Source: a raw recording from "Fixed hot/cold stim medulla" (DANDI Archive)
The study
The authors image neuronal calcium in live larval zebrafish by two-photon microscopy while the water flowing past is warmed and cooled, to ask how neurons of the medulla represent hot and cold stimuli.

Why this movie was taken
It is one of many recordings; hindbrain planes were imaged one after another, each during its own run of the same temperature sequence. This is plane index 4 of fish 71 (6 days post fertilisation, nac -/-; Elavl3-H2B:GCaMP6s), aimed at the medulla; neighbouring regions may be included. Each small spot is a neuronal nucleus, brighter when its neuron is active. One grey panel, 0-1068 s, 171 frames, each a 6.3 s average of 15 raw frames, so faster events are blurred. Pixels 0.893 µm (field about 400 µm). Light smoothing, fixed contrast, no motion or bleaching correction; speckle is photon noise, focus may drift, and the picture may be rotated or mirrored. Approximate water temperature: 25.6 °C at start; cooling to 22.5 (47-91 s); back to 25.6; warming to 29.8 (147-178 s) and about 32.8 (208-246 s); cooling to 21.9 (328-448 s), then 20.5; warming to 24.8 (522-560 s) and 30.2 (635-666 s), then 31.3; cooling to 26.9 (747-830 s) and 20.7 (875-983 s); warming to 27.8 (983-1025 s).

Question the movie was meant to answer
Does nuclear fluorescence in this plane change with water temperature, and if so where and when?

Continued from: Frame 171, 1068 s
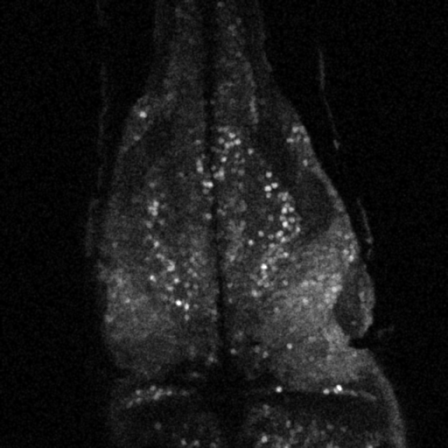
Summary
Sensory neurons carry water temperature to the hindbrain, where circuits can use it to guide swimming. In this plane, H2B-GCaMP6s reports that activity, slowly, in neuronal nuclei. Cooling recruited scattered neurons on both sides of the rostral medulla (63-88, 427-509 and 911-961 s) and, on one side, the probable cerebellum. Warming recruited bilateral bands beside the neuropil, appearing within one frame at 163 and 647 s, both near 27.6 °C, and weakly at 1030-1068 s. The bands lasted through hot plateaus, favouring a signal of warmth level, and faded during cooling (333-383 s, 773-817 s).

Other events did not track temperature simply. Movement shifted or smeared the plane at 31, 245, 547, 691 and 955 s. A broad medullary activation at 967-974 s spread to the medial tectum at 974-986 s, then subsided. Focus also cycled with the water: on each rewarming from cold (107, 521 and 993 s) the plane jumped to nearly the same depth. Another plane from this larva, recorded separately, shows a similar temperature-locked cycle.

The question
Partly. Medullary nuclear fluorescence changes with temperature, with comparable support in both directions. Cold recruitment begins within a steady plane (nuclei beside the neuropil rise about 1.5-fold from 44 to 88 s) and repeats in closely matched anatomy (88 and 930 s). The warm bands roughly double between 157 and 182 s, in closely matched anatomy, although indicator photophysics alone would generally dim them in heat. Both warm onsets, however, coincide with small plane steps, and one band lit at 553 s at only 24 °C after a movement, so swimming or arousal can also drive it. The movie cannot settle whether the same cells respond to warmth and cold, fully separate temperature level from rate, or separate either from swimming. Changes that arrive with a plane jump, including most caudal midline and spinal-end changes, are especially doubtful. Cerebellar brightening on one side follows each cooling, but its sharp losses at 521 and 993 s are partly focus.

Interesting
1. The warm bands may depend on thermal history. They are weak near 28 °C during cooling (377 s, 798-817 s), yet form at about 27.5-27.8 °C during warming (163, 647 s). Adaptation or sensitivity to cooling could explain this, but the anatomy in view differs clearly between the cooling and warming passes, so confidence is low. Volumetric imaging with motion correction, during matched upward and downward staircases, would test it.

2. Caudal midline neurons may be suppressed by heat: the same group, first prominent near 25 °C, weakens progressively through the first and third warmings. This could be release from, and return of, warmth-driven inhibition. Its appearances at 107, 521 and 993 s come with plane jumps, so confidence is low. Tracking the same cells through repeated steps in a volume, then silencing the warm-band neurons, would test it.

3. The activation at 967-986 s may be a struggle or arousal state that sweeps from the medulla to the medial tectum, perhaps the torus longitudinalis, over about 10 s. Real firing is likely, but cold need not be the cause: another plane from this larva shows a similar medullary burst during rewarming, near 23 °C. Tail recording, and repeating the sequence in paralysed larvae while recording motor nerves, would separate motor command, movement feedback and focus shift.

